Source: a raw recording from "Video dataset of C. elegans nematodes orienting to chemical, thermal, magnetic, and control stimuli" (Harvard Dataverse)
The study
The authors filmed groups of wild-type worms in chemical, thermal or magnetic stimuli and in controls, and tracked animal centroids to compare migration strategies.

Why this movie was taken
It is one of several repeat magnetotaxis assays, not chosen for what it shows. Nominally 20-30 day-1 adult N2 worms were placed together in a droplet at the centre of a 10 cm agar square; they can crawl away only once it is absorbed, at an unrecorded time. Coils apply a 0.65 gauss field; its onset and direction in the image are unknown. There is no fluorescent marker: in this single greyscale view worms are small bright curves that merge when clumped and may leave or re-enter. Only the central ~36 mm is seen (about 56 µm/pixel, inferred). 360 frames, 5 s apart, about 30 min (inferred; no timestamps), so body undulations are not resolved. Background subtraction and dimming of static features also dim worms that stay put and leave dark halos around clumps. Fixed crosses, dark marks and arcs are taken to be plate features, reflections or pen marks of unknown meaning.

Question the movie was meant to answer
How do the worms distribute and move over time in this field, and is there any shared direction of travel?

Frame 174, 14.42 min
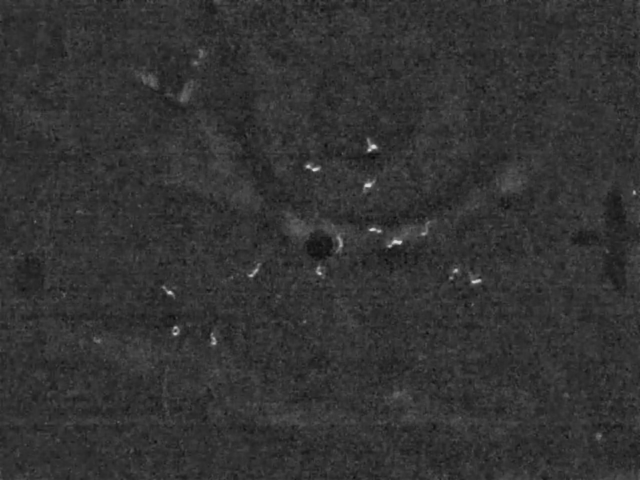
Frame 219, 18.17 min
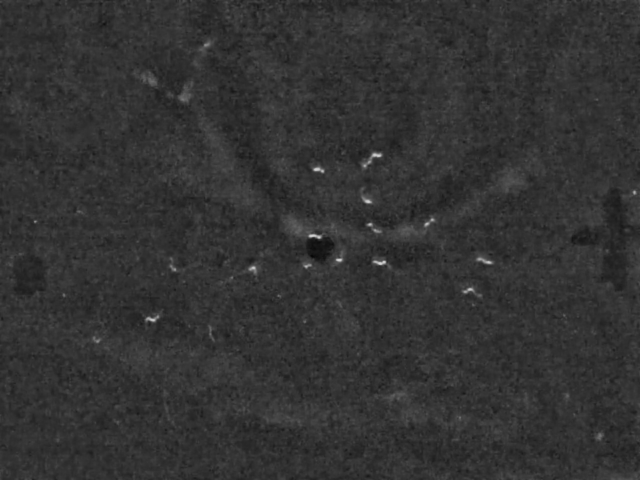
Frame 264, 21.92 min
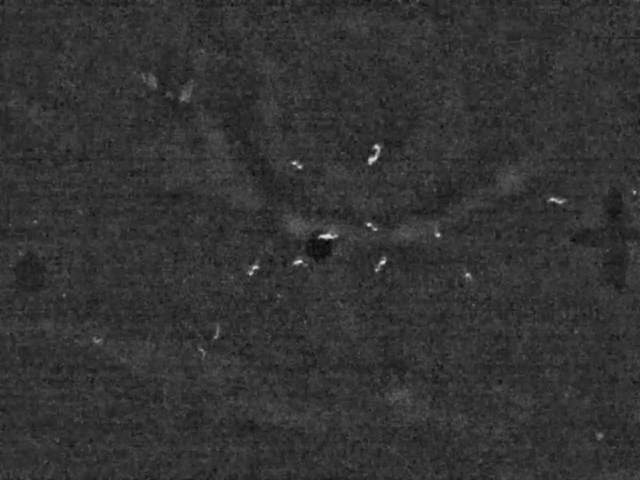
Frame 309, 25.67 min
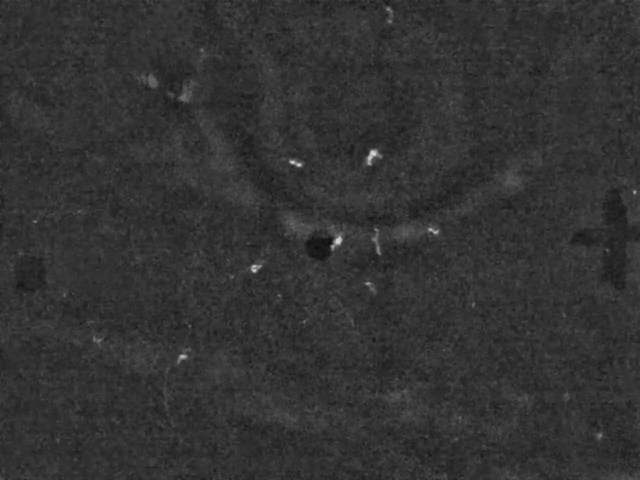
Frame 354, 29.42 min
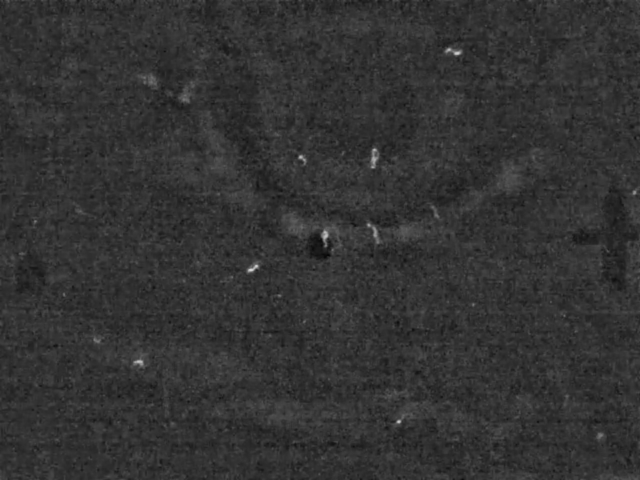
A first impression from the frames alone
Who resumes running depends on position: most outer worms run off, inner worms stay. At 18.17 min I place about six separate worms roughly 7-13 mm out and about ten bodies within about 6 mm. Over the next 6-7 min, five of the outer six appear to become the long-range runners and are lost from view; the sixth stays on its flank. The inner worms barely travel, apart from one that crawls into the knot and one that leaves the old pile's edge late. The notes describe runners and stationary worms but not this split by distance. One guess is that residue, moisture, or secreted or conditioned cues around the old pile suppress running, so that running resumes only beyond it. Another is that slow individuals simply never got far out, so position sorts pre-existing states.

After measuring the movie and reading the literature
Worms far from release resumed running; near ones stalled
In one movie, after nearly all the worms had slowed down, five of the six lying more than about 7 mm from the release spot set off again, while at most one of ten closer in did; why is untested, and none of five sister movies showed the same split.

The cause cannot be tested from these files: that needs worms placed on used, wet-blank and fresh spots. What can be tested is the pattern, and in this one movie it holds.

At 18.2 min six worms lie 8-13 mm from the release spot and ten or eleven within about 6 mm. Five of the six outer worms become runners by 25 min: left, top, right, down-left and down. The sixth stays. Of ten followed inner worms none goes more than 3 mm, except one that leaves at the very end; one crawls into the knot. The riskiest identity, where two left-hand worms pass, is clear frame by frame, and inner bodies remain visible (median 10, then 8).

The contrast is 5/6 against 0-1/10 (p 0.001-0.008; 0.035 on the least favourable count). It survives rescanning over times and distance cuts (p about 0.0002) and holding prior speed constant (p=0.02), though the frames that suggested the idea also test it. A stricter automatic rule catches only 3/6 against 0/11 at frame 219, and no excess from frame 261.

Before the split, worms slow everywhere to about 1.5 mm/min; then the 3-7 mm band falls to about 0.5 while the outer bands recover. Future runners and stayers did not detectably differ in earlier speed, which weakens the idea that slow worms never got out. Samples are small and some outer worms cannot be traced back.

Position as the cause is not shown. At 6 and 8 min, 9/15 and 7/14 inner worms left freely; at 12 min there is no split. In all five other movies worms run through the same zone. None of the five shows the split, but few offer isolated worms there, so this is weak. In CURR2 the pattern is opposite: far worms sat still while near ones moved. Followed across 7 mm, worms are slightly faster outside in MTX7 and NOFIELD1 and no different in MTX9, MTX1 or MTX4. A cue that builds up over 10-15 min remains possible. MTX9 is also sluggish, with straight runs half as fast as in four of the five others.

The most economical account is individual state: off food, worms shift to long-range travel at about this time, variably (PMC4358340, PMC12310198), and getting far out marks those inclined to leave. That inclination is inferred. What is left as new is small: near-immobile inner worms, and resumption that follows distance, in one movie. The dataset record does not mention it, and the preprint was not found.

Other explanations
1. Residue, moisture or worm-conditioned cue near the old pile suppresses resumption; about 23%. For: distance predicts running with prior speed held (p=0.02); five inner worms had 6-8 neighbours within 5 mm, outer ones 0-3; slightly faster beyond 7 mm in 2 of 5 other movies. Against: inner worms left freely earlier (9/15, 7/14), worms run through the zone in 5/5 other movies, and MTX9 itself shows no within-worm slowing. It would have to build up over 10-15 min; that is not excluded.

2. Poor condition of inner worms (drying, longer immersion, fatigue); about 12%. For: straight runs in MTX9 median 4.5 mm/min against 8.6-9.0 in four of five others (MTX4 5.7). No direct test.

3. Chance; about 10%. One movie, five or six onsets. Against: rescanned permutation p about 0.0002, though on the frames that suggested the idea and with hand-assigned onsets.

4. Slow individuals never got out; about 6%. Against: no detectable speed difference at f84-132, f150-175, f175-205. Small n, and some outer worms cannot be traced back.

5. Shared trigger (jolt, field change); about 3%. Three onsets fall at about f216-218 far apart, but the others at about f261, f273 and f291; field onset is unrecorded.

6. Artefact or wrong identities; about 1%.

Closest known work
Nearest: PMC4358340 (opened, passages). Worms off food switch after about 15 min from local to global search, at individually variable times. Same: timing and a switch to long paths. Differs, and left as new: inner worms here nearly stop rather than turn, and who resumes follows distance from a group release point (one movie, cause untested); neither appeared in the passages read.
PMC12310198 (opened, passages): individual switches may be stochastic sampling of one decaying reorientation rate; about half of worms show a single switch. Differs: reorientations, not pauses.
PMC10752585 (opened, passages): leaving a lawn arises probabilistically from roaming and is suppressed in dwelling. Same: state gates leaving. Differs: on food.
PMC3818405 (opened, passages): a sizeable fraction of off-food paths are directed over tens of minutes.
PMC5898907 (opened, passages): same group's 30 min assay; passages read concern satiation and field geometry.
PMC5543152 (abstract only): pheromones usually repel adult hermaphrodites, opposite to suppression near the pile.

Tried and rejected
My earlier statement that a pattern among 16 worms is easily produced by chance was too strong: the rescanned permutation argues against it, and I lowered chance to 10%. A one-minute onset hazard found 0/101 inner and 1/42 outer onsets after f144 in MTX9; it missed runs that can be seen, so its null is not used. The same measure in MTX4 is contaminated by edge noise. Nearest-neighbour distance does not separate the groups (inner 1.6-3.1, outer 1.9-9.4 mm); counts within 5 mm do, but are confounded with radius. Static specks depress zone speeds in NOFIELD1 and MTX1, so within-track crossings were used. Drift and repeated frames were ruled out.

